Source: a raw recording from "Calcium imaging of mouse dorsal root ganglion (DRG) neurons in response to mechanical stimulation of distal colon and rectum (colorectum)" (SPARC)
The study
The authors remove mouse colorectum with its spinal nerves and dorsal root ganglia (DRG) still connected, stimulate the colorectum mechanically (distension, mucosal shear) and chemically, and image which DRG neurons respond and where they lie.

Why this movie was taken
It is one of many recordings, made to survey colorectal afferents across ganglia. It shows the T13 ganglion of a 19.5-week female in the zymosan group; the file name indicates mucosal shear (fluid flow along the lining). VGLUT2 sensory neurons express GCaMP6f, brighter when calcium rises. Only a small share of a ganglion's neurons serve the colon. Top: widefield fluorescence, reduced in size. Bottom: same field, aligned, each spot's rise over baseline relative to its surroundings (black none, white 4%), lightly smoothed in space and time. It hides field-wide changes; focus shifts, movement or debris can light it up, and rings or crescents are probably dust. 175 frames, listed as 0 to 34.8 s, one kept in 12 of 2100, so brief events can be missed. The record's frame rate and pixel size do not fit this file; scale and stimulus onset are not recorded. It may be uneventful.

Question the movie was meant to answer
Do any neurons in this ganglion change calcium during mucosal shear, and if so which, where and when?

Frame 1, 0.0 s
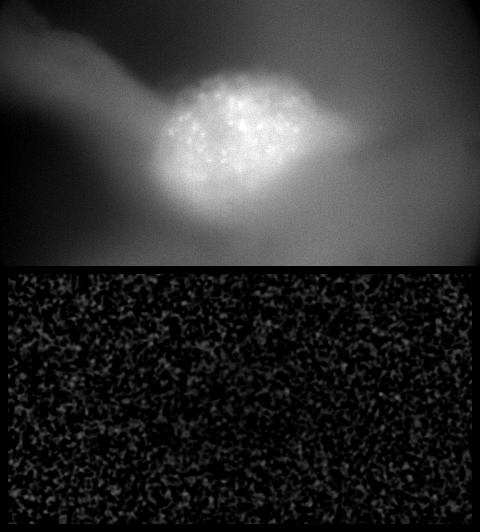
The T13 ganglion houses the cell bodies of sensory neurons whose single axon splits in two, one branch running out to the body and viscera, the other into the spinal cord. Here it appears as a bright oval swelling along a dimmer nerve trunk, packed with small, rounded somata. VGLUT2 neurons are glutamatergic and include many nociceptors; those reaching the colorectum from thoracolumbar ganglia generally travel in the splanchnic nerves. When fluid shears the mucosa, force on their endings should open mechanically gated channels, and the resulting spikes would travel toward the cord and invade the soma, where voltage-gated calcium channels admit calcium and GCaMP6f brightens. Zymosan, a yeast wall extract, is commonly used to inflame the colon and can sensitise such endings, but one recording cannot show that.

At the start the ganglion looks quiet. Scattered somata stand out steadily bright, which probably reflects more indicator, higher resting calcium or a position nearer the focal plane, and does not by itself mean firing. The rise map carries only fine speckle, equally present off the ganglion, so no neuron stands above noise. With few colonic neurons expected, any response should be one or a few isolated cells brightening against silent neighbours.

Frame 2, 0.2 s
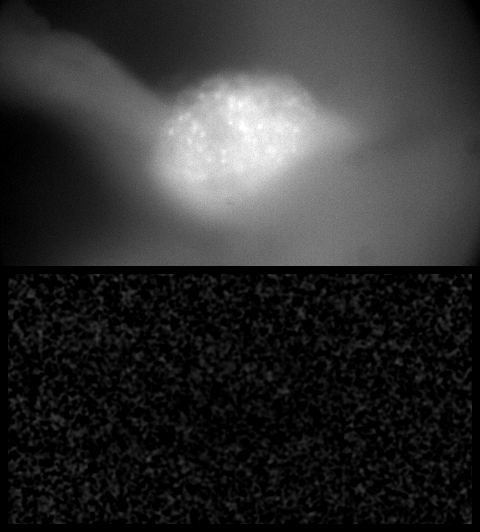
The ganglion's neurons remain quiet: the same somata stay bright in the same places, and no cell-sized spot rises above the speckle, which is as strong off the ganglion as on it. The speckle is fainter than before, probably because the time smoothing has more frames to average here, so it should not be read as calcium falling.

GCaMP6f typically brightens within tens to a few hundred milliseconds of a spike burst, so a strongly firing neuron could already have begun to show if this interval is timed correctly. A single spike may add too little somatic calcium to exceed this noise. The silence therefore argues against vigorous firing in the neurons in focus, but it cannot say whether the colonic afferents are unresponsive or the shear has simply not begun.

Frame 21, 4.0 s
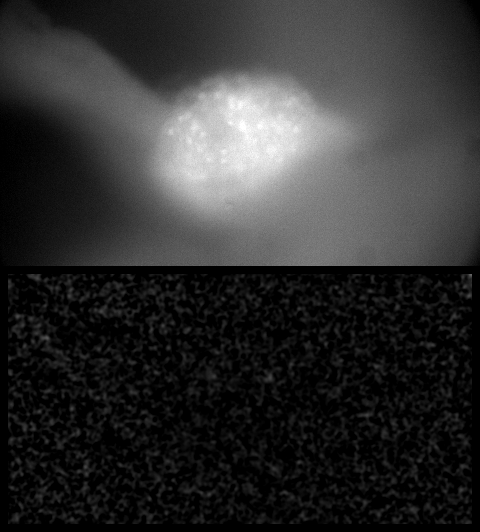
The ganglion still shows no clear calcium response about 4 s in. The somata that were bright at the start keep their pattern, and none brightens convincingly against its neighbours.

One place deserves watching. In the half of the ganglion away from the thick nerve trunk, toward its upper margin, a faint cell-sized spot recurs at the same position from about 0.8 s onward, whereas noise speckle should move about at random. It barely exceeds the speckle and does not grow steadily. A neuron firing a few spikes, or one with slowly rising resting calcium, could look like this, but so could a bright soma shifting slightly in focus. A vigorous burst would more typically give a fast rise and slower decay, which is absent here.

The rise map also brightens faintly along the nerve trunk at 4.0 s, probably from slight tissue movement rather than axonal calcium. With shear onset unknown, this may still be baseline.

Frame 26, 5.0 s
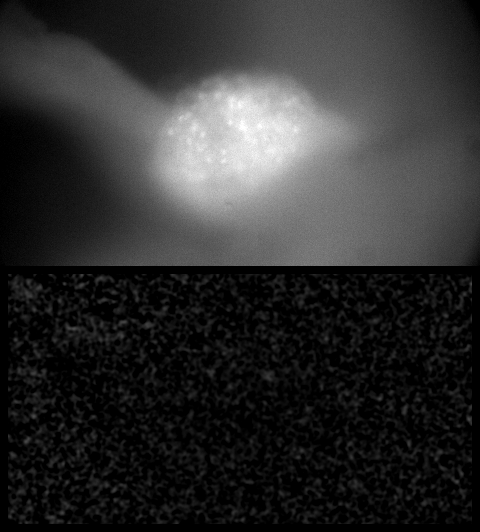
One neuron may be holding slightly raised calcium, but the clearest change by 5.0 s is mechanical. The spot in the half away from the thick trunk stays in place, most clearly from about 4.4 to 4.8 s, and weakens a little by 5.0 s. It has been raised by less than 1% since the first second, without a definite onset, so sparse irregular firing would fit, but so would slow drift in resting calcium or in tissue position. In widefield, glow from out-of-focus neurons dilutes a single cell's signal, so the true change could be larger.

At 4.8 s the whole field dims by about 2%, including tissue with no focused somata, so this is a change in light and not a fall in calcium. By 5.0 s the trunk, nearly still until now, has dropped by roughly two thirds of a soma's width, which explains the streaks along its margin better than axonal calcium. A pull from the gut or the start of flow could do this, but shear onset is not recorded.

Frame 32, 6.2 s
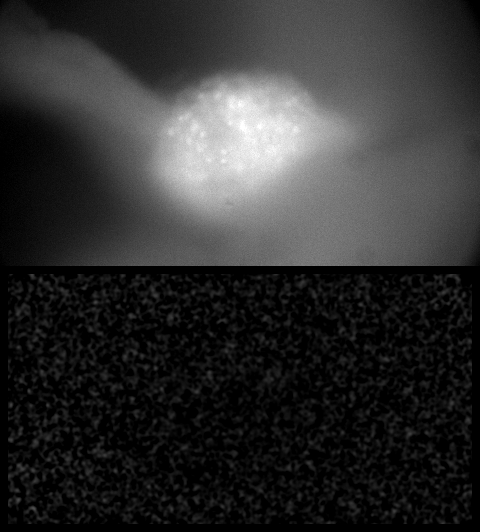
The candidate neuron's faint signal is clearest again at about 5.4 to 5.6 s and then weakens, leaving the ganglion essentially quiet at 6.2 s. A few spikes letting in a little calcium, later pumped out or buffered, could give this waxing and waning. However, it coincides with movement: the whole ganglion slides by less than a tenth of a soma's width between 4.8 and 5.4 s, and the field-wide dimming that began at 4.8 s reverses by about 5.4 to 5.6 s. The rise stays near 1% and has no sharp onset.

The trunk's glow peaks near 5.2 s while its edge sits low, and is gone by 5.6 s, while the spot remains. The trunk's movement therefore does not fully explain the spot, although the slower shift of the ganglion might. A second, weaker spot nearer the trunk shows at 5.2 to 5.4 s, close to the trunk's peak, so it is more doubtful. No neuron yet shows a convincing shear response.

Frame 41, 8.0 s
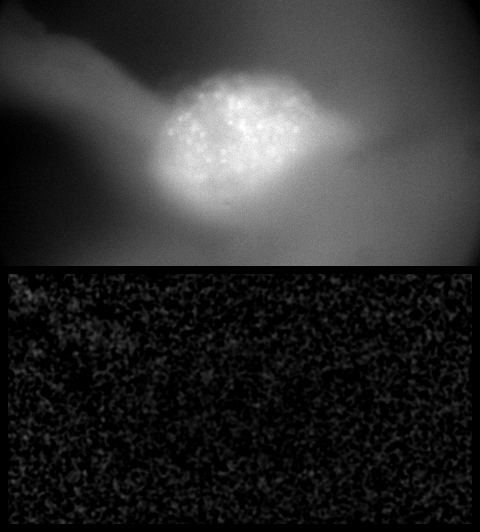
The ganglion's neurons show no new response from 6.2 to 8.0 s: the bright somata keep their pattern and no fresh cell-sized rise appears. The candidate in the half away from the trunk does not return to rest. Averaged from 6.8 to 8.0 s it still stands about half a percent above baseline, although single frames barely separate it from speckle. A rise this slow and small, never stepping up, gives little support to a burst of shear-driven spikes and fits slow drift of tissue position or resting calcium.

The only organised change lies in the nerve trunk. It lights up at 6.4 s along its margins beside a dark core, with its edge displaced upward, fades by 6.8 s, and brightens along its core from 7.4 to 8.0 s as the edge drops again. Axons firing together could raise calcium there, but no somata brighten with them. Signal that swaps between margin and core as the edge moves better fits the trunk flexing, perhaps with bath flow, although subtracting the surroundings can also darken the flanks of a real rise.

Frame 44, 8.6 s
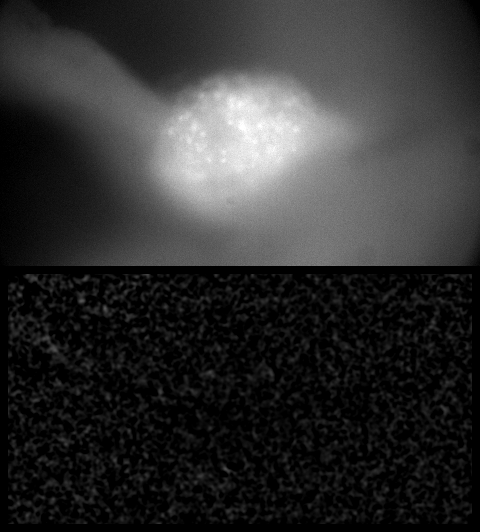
The ganglion stays largely quiet, but two weak cell-sized signals return. From 8.2 to 8.6 s a faint spot shows in its upper part nearer the trunk, joined by about 8.4 s by one in the half away from the trunk, close to the earlier candidate. Both seem to lie where spots appeared at about 5.2 to 5.4 s. Repeated rises at fixed places could be two neurons firing sparsely, each burst admitting a little calcium that is then cleared. However, neither soma brightens visibly in the raw fluorescence, and both rises barely exceed the speckle.

Their joint return favours a shared cause, either common input or slight motion. Motion has support: the trunk's diffuse glow fades by 8.4 s and gives way to a streak along its lower side by 8.6 s, as flexing would produce, and a streak at a dark speck near the ganglion's lower margin also suggests a shift. No shear response is established.

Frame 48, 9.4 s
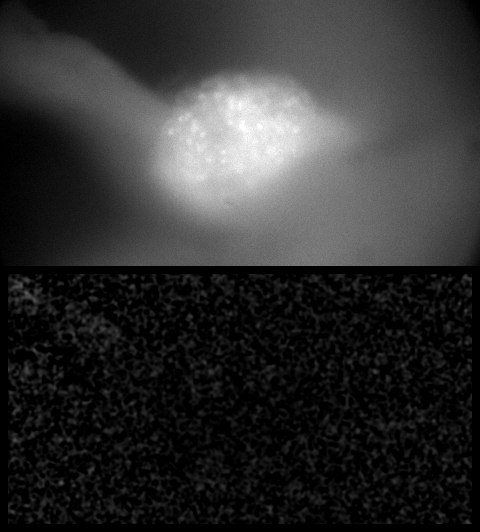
The ganglion's neurons show no firing that stands out to 9.4 s: the two weak cell-sized signals clearest up to 8.6 s sink toward the speckle from 8.8 s, and no soma brightens distinctly. They do not end cleanly, because averaged over this interval both places still sit roughly 0.4% above baseline. Such a persistent, shallow elevation lacks the onset and decay of a spike burst, and its small fluctuations occur as the trunk's pattern changes, so slight motion or drift is more likely than brief afferent firing.

The nerve trunk keeps changing, and its order argues against axonal calcium. At 8.8 s its margins are faintly raised around a dark core while its edge sits high; this weakens by 9.0 s, has mostly gone by 9.2 s, and at 9.4 s a diffuse patch lights the part that was dark as the edge sits low. Axons firing together would more likely raise the same bundle and then decay, whereas a trunk that tilts or flexes could swap bright and dark zones this way. What moves it is unknown; bath flow or gut movement pulling on the attached nerves are guesses. No shear response is evident.

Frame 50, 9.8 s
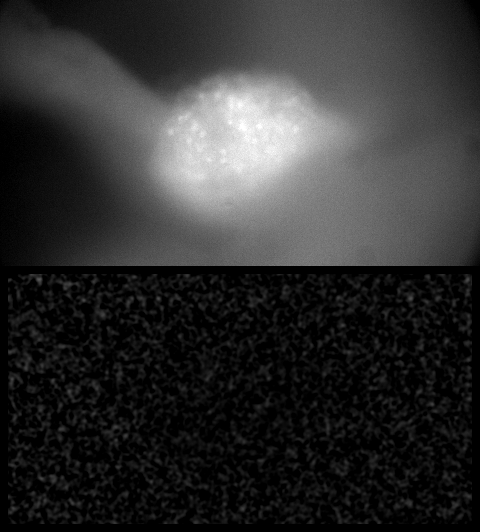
The ganglion's neurons stay quiet through 9.8 s: the bright somata keep their pattern, and no cell-sized rise strengthens. Neither of the two weak candidates stands out again, so there is still no sign of a colonic afferent firing steadily.

The nerve trunk's diffuse patch weakens by 9.6 s and is lost by 9.8 s. Calcium clearing from axons could produce such a fade. However, the trunk's edge moves back up over the same 0.4 s, by about two thirds of a soma's width, while the ganglion shifts in the same direction by less than a tenth of that width. The trunk is therefore flexing against a nearly fixed ganglion, which strengthens the earlier reading of movement. Nothing shows that focus on the somata was lost, so this quiet argues against strong firing in the neurons in focus but leaves sparse firing and deeper cells open.

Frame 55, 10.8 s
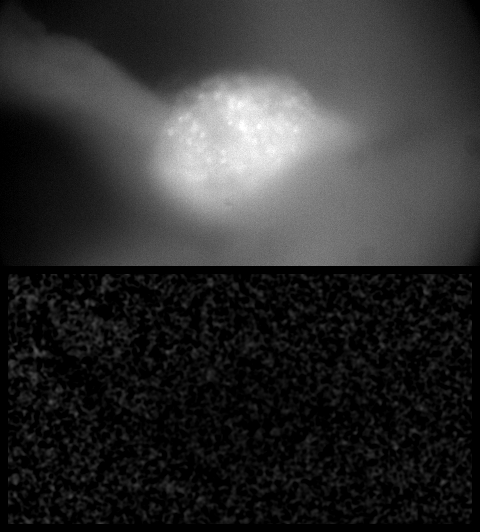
The ganglion's neurons show no clear calcium response through 10.8 s. The bright somata hold their pattern, and at most a faint spot lingers from 10.4 to 10.8 s in the upper part nearer the trunk, roughly where a weak candidate appeared earlier. It barely exceeds the speckle, and no soma visibly brightens in the raw fluorescence, so firing is not established.

The nerve trunk repeats its earlier sequence. Its margins rise around a dark core at 10.0 s, fade through 10.2 s, and are lost by 10.4 to 10.6 s; the core then glows diffusely at 10.8 s. The trunk's upper edge also sits lower than at 9.8 s, while the somata stay put. This repeat, about 1.2 to 1.4 s after the last by the listed times, points to rhythmic flexing rather than axonal calcium. Pulsatile perfusion is a plausible driver, as is gut pulling, but sparse sampling could distort the true rhythm.

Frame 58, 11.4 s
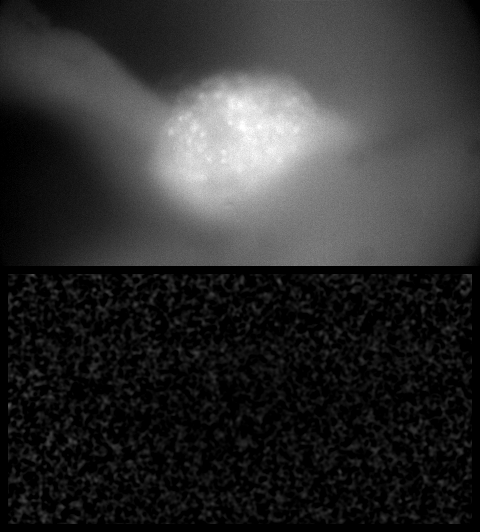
The ganglion's neurons remain without a clear calcium response through 11.4 s, while the attached nerve trunk completes another flexing cycle. The trunk's core glow peaks at 11.0 s between darker flanks, weakens by 11.2 s and is lost by 11.4 s, as its upper edge moves back up by nearly a soma's width. Because the same glow and edge shift recur together about 1.4 to 1.6 s after the last cycle by the listed times, mechanical movement explains the trunk better than axonal calcium.

The weak candidate in the ganglion's upper part nearer the trunk is still faintly present at 11.0 s, weaker at 11.2 s, and lost in the speckle by 11.4 s. Its fade alongside the trunk's makes motion the likelier source this time, although a neuron clearing a small calcium load is not excluded. No shear response is established.

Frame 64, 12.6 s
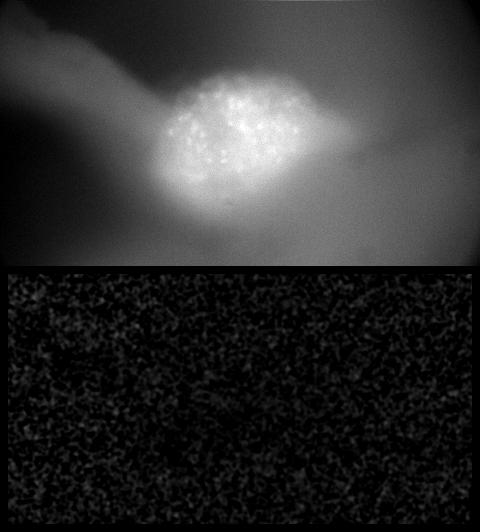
The ganglion's neurons stay quiet through 12.6 s. The bright somata keep their places, and neither weak candidate returns as a distinct cell-sized rise, so no colonic afferent shows the sustained calcium increase that vigorous firing should produce.

The nerve trunk appears to be starting another flexing movement. It is lost in the speckle from 11.6 to about 12.2 s, then its core begins to glow faintly at 12.4 s and more clearly at 12.6 s above a darker flank, with its upper edge again lower than at 11.4 s. The somata are no sharper than before, so there is no sign of a focus change. Faint texture among the somata nearer the trunk at 12.6 s is too weak and scattered to read as neurons firing together.

The core glow returns about 1.6 to 1.8 s after its last peak, weaker this time and without a clear margin phase beforehand, so the rhythm is only approximate. No shear response is established.

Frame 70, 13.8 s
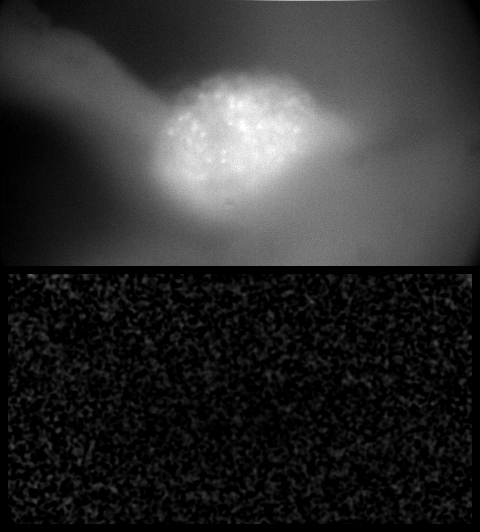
The ganglion's neurons show no distinct response from 12.6 to 13.8 s. The bright somata keep their places and pattern, and the faint texture among the somata nearer the trunk is gone by about 13.0 s, without the slower, cell-shaped decay expected if neurons had fired together. The candidate in the half away from the trunk is faintly raised again, by roughly 0.4% from about 13.2 s, but it creeps up without a step, which suits slow drift better than a burst of spikes.

The nerve trunk's core glow does not build. It is still faintly present at 12.8 s and lost in the speckle from about 13.0 s, with no clear margin phase after it, so this was at most a weak movement and the trunk's rhythm is less regular than the earlier repeats suggested. With the trunk calmer, motion is less likely to be masking a strong somatic response, yet none appears: either the shear has not started, or the neurons in focus are not firing vigorously.

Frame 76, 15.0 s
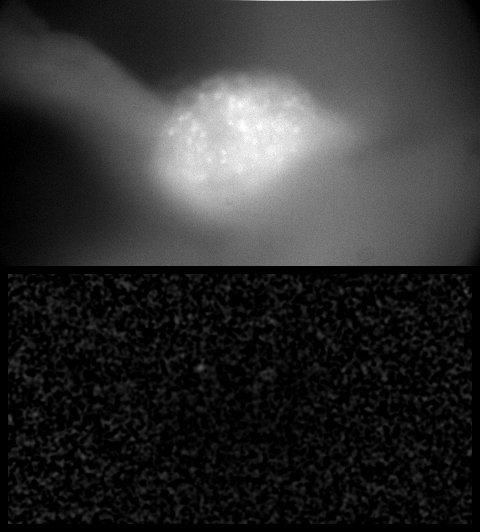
One neuron in the ganglion's upper part nearer the trunk now gives the most spike-like calcium rise so far. It cannot be told from the speckle through 14.6 s, then at 14.8 s its soma brightens by about 3% against its surroundings within one retained frame and holds at 15.0 s. That abrupt step in one compact, otherwise dim cell suits one or a few spikes opening somatic calcium channels. Tested neighbouring somata change by no more than about half a percent, and the ganglion is nearly still, so movement explains it poorly. It is a different cell from the earlier weak spot nearer the trunk, about two soma widths away.

A fainter, more diffuse patch in the half away from the trunk is also present, but it was already slightly raised before 14.6 s, so the two do not start together and shared input is not indicated. The trunk shows only a weak core glow. A decay at the same soma would strengthen the calcium reading; with shear onset unknown, a mucosal response is not yet established.

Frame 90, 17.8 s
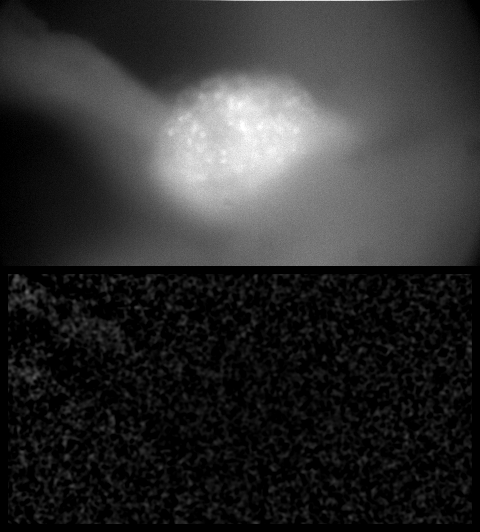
The neuron in the upper part nearer the trunk gives two brief calcium transients, making it the best candidate for real firing so far. Its first rise falls to about 1% by 15.2 s and to baseline by 15.4 s; it steps up again by about 2.4% at 15.6 to 15.8 s, is near 1% at 16.0 s and back at baseline by about 16.4 s. Fast steps followed by decay within half a second or so at one fixed soma are what spikes loading and then clearing calcium should produce; in mouse lumbosacral ganglia, somatic GCaMP6f resolved single spikes up to about 4 Hz (PMC6513768). Colorectal mucosal afferents are usually silent and fire brief bursts when the mucosa is stroked (PMC6288476), so this pattern could fit one. It remains small, in one cell, and untied to the stimulus. The candidate away from the trunk stays diffusely raised by about half a percent, without matching transients, and fades after about 16.4 s.

From 17.4 to 17.8 s the trunk's upper edge drops and its core glows, as in earlier flexing cycles, while the somata stay silent. Movement explains that better than axonal calcium.

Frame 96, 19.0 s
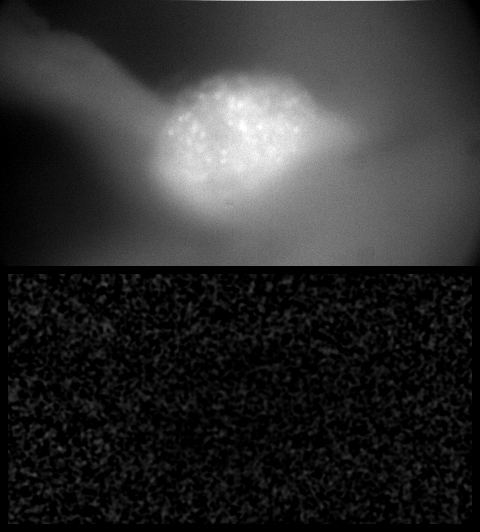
The ganglion's neurons stay quiet from 17.8 to 19.0 s. The bright somata keep their places, and none of the earlier candidates returns as a cell-sized rise, so no neuron in focus shows the calcium load that vigorous afferent firing should produce. The neuron that gave two brief transients near 15 and 16 s does not clearly repeat them, so if it fired, it did so only briefly.

The nerve trunk's core glow persists at 18.0 s, weakens by 18.2 s and is lost by 18.4 s. It returns faintly at 18.6 to 18.8 s and fades again by 19.0 s. Through this its upper edge is low whenever the core glows and moves back up toward its usual position by 19.0 s, while the somata shift far less. Flexing therefore still explains the trunk better than axonal calcium. This lowering lasts longer than the earlier swings and is not followed by a margin phase, and that uneven timing weakens the case for a regular driver such as pulsatile perfusion. No shear response is established.

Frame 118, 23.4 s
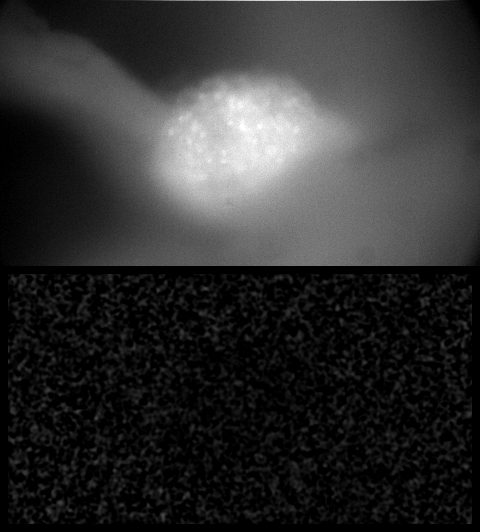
The ganglion's neurons stay at rest from 19.0 to 23.4 s. The bright somata keep their places and pattern, none of the earlier candidates returns, and no cell-sized rise holds its position. The nerve trunk is nearly quiet too, with faint, patchy flicker and at most a brief, weak core glow near 22.6 s.

This calm is informative because movement is now less likely to hide or mimic a response. The speckle is also somewhat weaker over the bright ganglion than over the dim tissue around it, so a sustained rise of a few percent in a focused soma should stand out. A colonic afferent firing steadily would probably keep calcium entering faster than pumps and buffers clear it, and nothing here suggests that. Single spikes, very brief bursts or neurons deeper in the ganglion could still go undetected. With shear onset unknown, this may be unstimulated baseline or a ganglion without strongly responsive neurons in focus.

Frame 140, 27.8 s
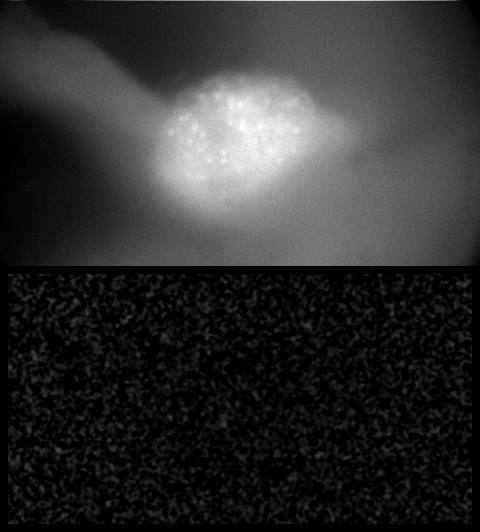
The ganglion's neurons stay quiet from 23.4 to 26.8 s, with the bright somata keeping their pattern and none of the earlier candidates returning. At 27.0 s one new place changes: the small pair of bright somata in the lower central part of the ganglion rises by about 1% against its surroundings within one retained frame, and holds at roughly 0.8% through 27.8 s.

A few spikes opening somatic calcium channels could raise GCaMP6f fluorescence abruptly like this, and continued low-rate firing could hold it there. The ganglion itself is almost still across the step, and the nerve trunk shows no organised glow, so flexing is a weaker explanation, although the trunk's edge does make a small movement at 27.0 to 27.2 s. The rise only just exceeds the noise of these bright cells, so a slight local focus shift remains possible. A decay at the same somata would favour calcium; no shear response is established.

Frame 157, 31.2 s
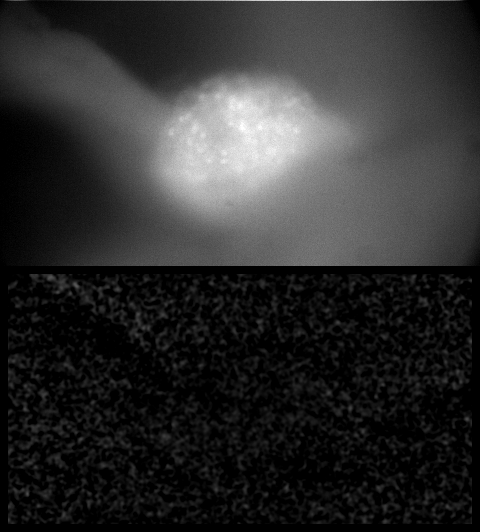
The lower central pair of somata holds its slight rise and then loses it. The signal stays near 0.8 to 1% until about 29.4 s, falls to roughly half a percent by 29.6 to 30.4 s and is lost by about 31 s. Its abrupt start and slow fade could be a neuron firing at a low rate and then clearing calcium, but a plateau of more than 2 s at 1% also fits local drift, because the ganglion is creeping slowly in one direction at the same time. Other tested places in the ganglion show no matching rise.

At 31.0 s the whole field abruptly dims, by about 5% within 0.4 s. The ganglion loses about 3%, the surrounding tissue about 7% and the darkest part of the field more still, so this is a change of light reaching the camera and not a fall in neuronal calcium. The ganglion shifts slightly in the same moment. The trunk's bright upper margin and dark core appear with it at 31.2 s, together with faint texture across the ganglion, and probably reflect this uneven dimming. A switch of flow, fluid level or stray light could be responsible; none is recorded. No shear response is established.

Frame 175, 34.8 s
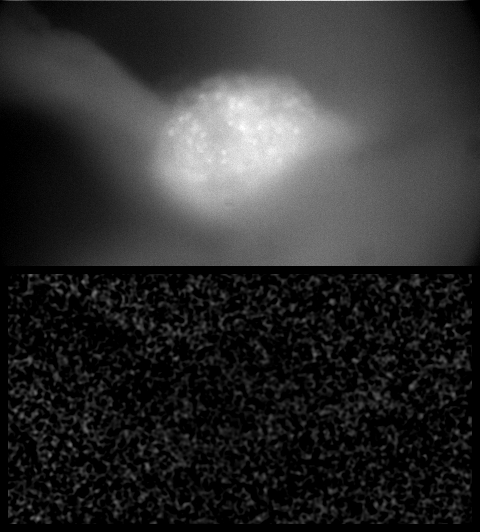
The ganglion's neurons end the recording without a new calcium response. From 31.2 to 34.8 s the bright somata keep their pattern, and the lower central pair does not light again, so its single weak rise near 27 to 30 s stays unconfirmed.

The whole field stays about 5% dimmer than before 31.0 s. The trunk's raised upper margin beside a darkened core persists for the same reason: the trunk itself lost more light than the tissue just above it, and its edge has not moved lastingly from where it lay at 28 to 30 s. A faint patch along the ganglion's lower edge nearest the trunk comes and goes from 31.2 to 34.2 s. It is broad and diffuse, and so better fits uneven dimming or edge movement than one firing soma. The stronger speckle at 34.8 s covers the whole field, probably because time smoothing has fewer frames to average at the end.

Overall, no neuron in focus shows a sustained mucosal shear response. The one soma with two brief transients near 15 and 16 s remains the best sign of firing. Sparse firing, deeper cells and brief events between the retained frames remain possible.

